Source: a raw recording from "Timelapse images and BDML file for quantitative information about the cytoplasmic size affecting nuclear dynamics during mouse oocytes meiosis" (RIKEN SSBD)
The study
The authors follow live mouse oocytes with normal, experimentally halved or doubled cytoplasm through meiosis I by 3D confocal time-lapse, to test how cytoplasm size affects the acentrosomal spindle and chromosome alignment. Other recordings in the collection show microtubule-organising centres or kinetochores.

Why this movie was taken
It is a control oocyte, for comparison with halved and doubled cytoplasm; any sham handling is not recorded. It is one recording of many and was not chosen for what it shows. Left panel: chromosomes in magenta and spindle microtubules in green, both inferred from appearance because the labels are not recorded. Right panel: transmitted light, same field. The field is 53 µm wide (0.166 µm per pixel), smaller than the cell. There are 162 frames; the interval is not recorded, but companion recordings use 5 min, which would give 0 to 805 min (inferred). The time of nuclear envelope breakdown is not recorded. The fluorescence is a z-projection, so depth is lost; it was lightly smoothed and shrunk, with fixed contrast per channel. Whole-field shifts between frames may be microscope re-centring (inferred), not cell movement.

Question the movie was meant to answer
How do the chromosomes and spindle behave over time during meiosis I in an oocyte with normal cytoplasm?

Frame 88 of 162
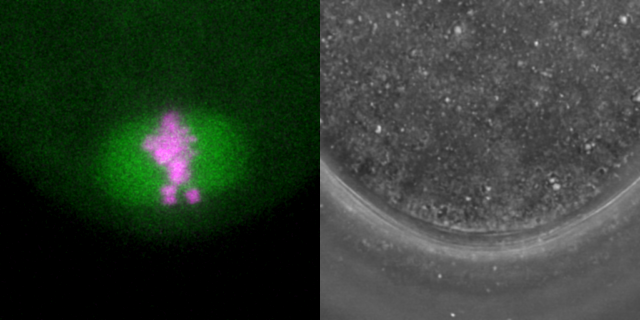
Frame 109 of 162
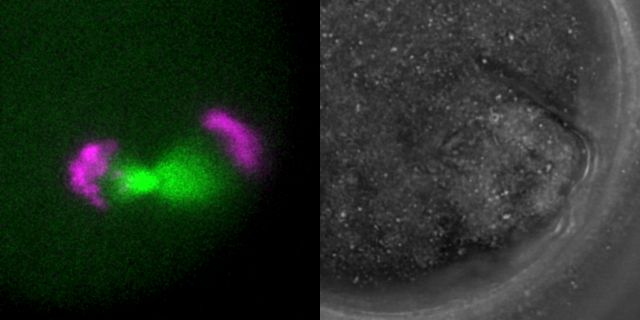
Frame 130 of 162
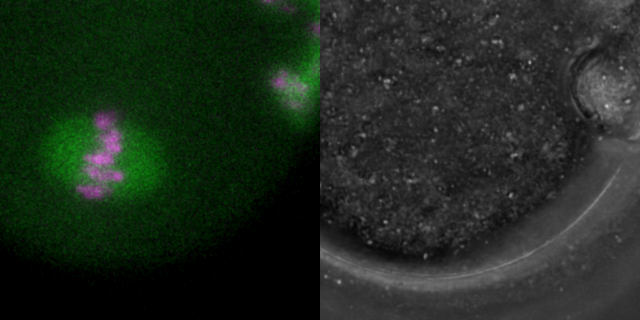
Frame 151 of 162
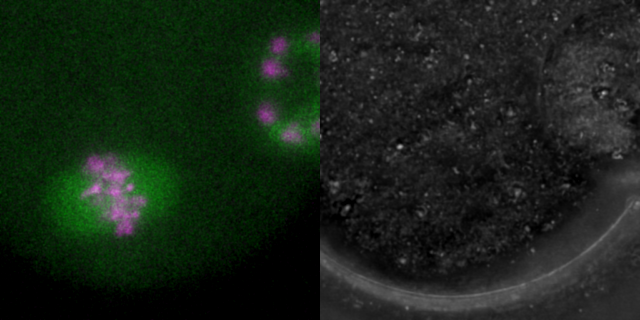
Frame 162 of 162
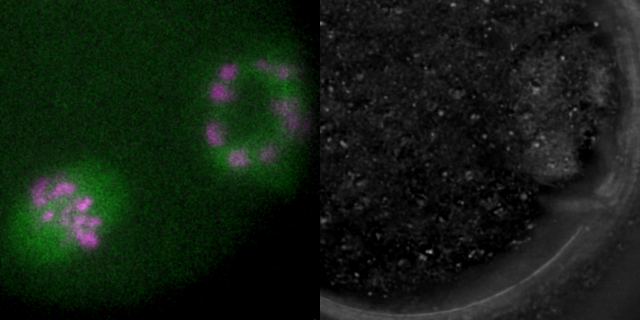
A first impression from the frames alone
The meiosis II spindle turns through roughly 70 degrees, from pointing obliquely at the nearest cortex to lying along it, while the polar body hardly moves. Seen: at frames 125 and 129 the spindle axis slopes toward the nearest cortex. It is about level at frames 134 to 143, slopes the other way by frame 148, and lies roughly parallel to that cortex at frames 157 and 162. From frame 129 on, the direction from plate to polar body changes only a few degrees, and from frame 134 the polar body keeps the same recognisable face. This argues against whole-egg rotation, in plane or out of plane, and also limits it as a cause of the plate opening at frames 148 to 151 and 162. Established: mouse metaphase II spindles usually lie parallel to the cortex, and cortical actin helps hold them there. Inference: the spindle itself is turning into alignment with the cortex as the projected gap narrows, so the late narrowing is probably real approach. The earlier notes treated whole-egg rotation as equally likely.

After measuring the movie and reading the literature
Egg's second spindle turns beside a still polar body
In one control mouse egg (1 of 1 in which this could be tested) the second meiotic spindle turned by roughly 45 to 60 degrees, and during the later part the polar body and egg coat stayed still, but the turn did not end parallel to the nearest visible edge of the egg.

After the first polar body forms, a mouse oocyte builds its second spindle, which normally lies parallel to the cortex (stated in PMC8448345, a check, and PMC3179692). The first reader saw this spindle turn about 70° into alignment with the nearest cortex beside a still polar body. The deciding measurement, the 3D angle to the cortex, cannot be made from these projections.

In this one oocyte the turn is real. The plate normal goes from about +15° (frames 124-129) through -4° to -45° (157-162), and the microtubule outline from +17° to -29°. So it is roughly 45-60°, with channels differing by up to 16°.

From about frame 141 the egg does not appear to turn with it. The polar body pattern stays within a few degrees, the zona does not rotate in 10 of 11 sampled frames, and the plate keeps its place to about a micrometre. Before frame 136 the polar body cannot be registered, so the claim from frame 129 is unsecured. Cytoplasmic granules do not persist between frames and cannot test rotation.

The stated endpoint is not supported in projection. The axis is near-parallel to the nearest fitted edge in 6 of 6 measurable frames of 130-135 and in 0 of 6 of 157-162. It does end parallel to a lower-right stretch of cortex, but that is about 20 µm away, against 15-17 µm to the lower edge. The gap narrows mainly before frame 140, before the late turn.

Projection could produce this mismatch. The plate lies about 17 µm from the projected egg centre, against 23-26 µm in the other control. If it is equally cortical, its cortex is tilted, and the spindle could swivel while staying parallel. Plate width follows this overall (rho 0.74, n=25), but much of that is a shared trend in time (0.30 after removing it), there is no relation within frames 148-162, frame 157 contradicts it, and plates in the other control are as wide without it. I give the swivel 0.4, a truly oblique or wobbling spindle 0.3 and the reader's alignment 0.2.

The other control shows the ordinary event, 1 of 1: its spindle goes from nearly radial to nearly parallel soon after extrusion. It cannot test the late turn, which stays a single case. The nearest opened papers concern turning after activation. What remains is a modest observation: one unactivated second spindle turned late without moving away from its place. Cause and mechanism are untested; the z-stacks would decide.

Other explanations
1. First reader: the turn brings the spindle into alignment with its nearest cortex. For: the other control does this early, and the axis ends parallel to the lower-right cortex. Against: 0 of 6 final frames are near-parallel to the nearest projected edge, while 6 of 6 frames of f130-135 are; most narrowing comes first. The nearest cortex may be out of plane, so this is not excluded. 0.2.
2. The spindle becomes truly oblique or wobbles, weakly held, perhaps from imaging or handling. For: final angle 46-52° (green), plate width jumping between f157 and f158 (3.2 to 4.4 µm), projected gap wider than in the other control. Against: projected gap is not true gap. 0.3.
3. Egg rotation. An in-plane rotation of 35-45° about the egg centre would move a plate 17 µm out by 10-13 µm; it moves about ±1.3 µm in the zona frame (f142-162). Not excluded: rotation about an axis passing near the plate with a polar body that does not follow, or rotation before f136. Granules cannot decide: consecutive-frame matches (mean peak r 0.17-0.37) are close to those for unrelated frames (0.16-0.24), although a synthetic 5° turn is recovered at r 0.73-0.84. 0.1.
4. Projection or shape artefact for the whole turn: two channels turn the same way by several times their scatter, so 0.05. It could well account for the 16° channel difference and for 'parallel' or 'oblique' as such.
Rivals 1, 2 and the swivel are alternatives for 3D alignment; 3 and 4 are alternatives to spindle turning.

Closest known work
Nearest opened: PMC8448345 (passages). Same: live mouse oocytes with chromosomes and microtubules labelled; states that the metaphase II spindle is actively kept off-centre and parallel to the cortex; measures the spindle-cortex angle; reports 10 of 35 PLK1-inhibited spindles that 'spin around the cell periphery'. Differs: eggs were activated, and the controls turn toward perpendicular in anaphase II.
PMC3179692 (opened in passages). Same: MII spindles usually lie parallel to the cortex. Differs: rotation to perpendicular after activation, by cap protrusion and furrowing.
PMC7253481 (search only; not opened): spindle bipolarization, including meiosis II.
PMC3072972 (search only; not opened): Arp2/3 in asymmetric division.
Left as possibly new: only a late azimuthal turn of an unactivated second spindle at a fixed place, in one oocyte. No paper measuring that was found in ten searches of open titles and abstracts.

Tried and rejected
Fixed-threshold green moments: spoiled by field edge and background. Free-radius cortex fits before f124: unstable, replaced by fixed R 33 µm; the normal shifts from 58° at f122 to about 93° at f130, partly because little of the edge is visible early, so angles to the normal before about f126 are not used. Polar-body registration before f136: low r. Zona fits at f126, f130, f140 and f154 gave rotations of 4-11° in size against 0-1° in neighbours; treated as misfits, but not proved so. Plate width as a tilt gauge: failed within f148-162, in first differences, at f157 and in the other control. Granule matching: uninformative.

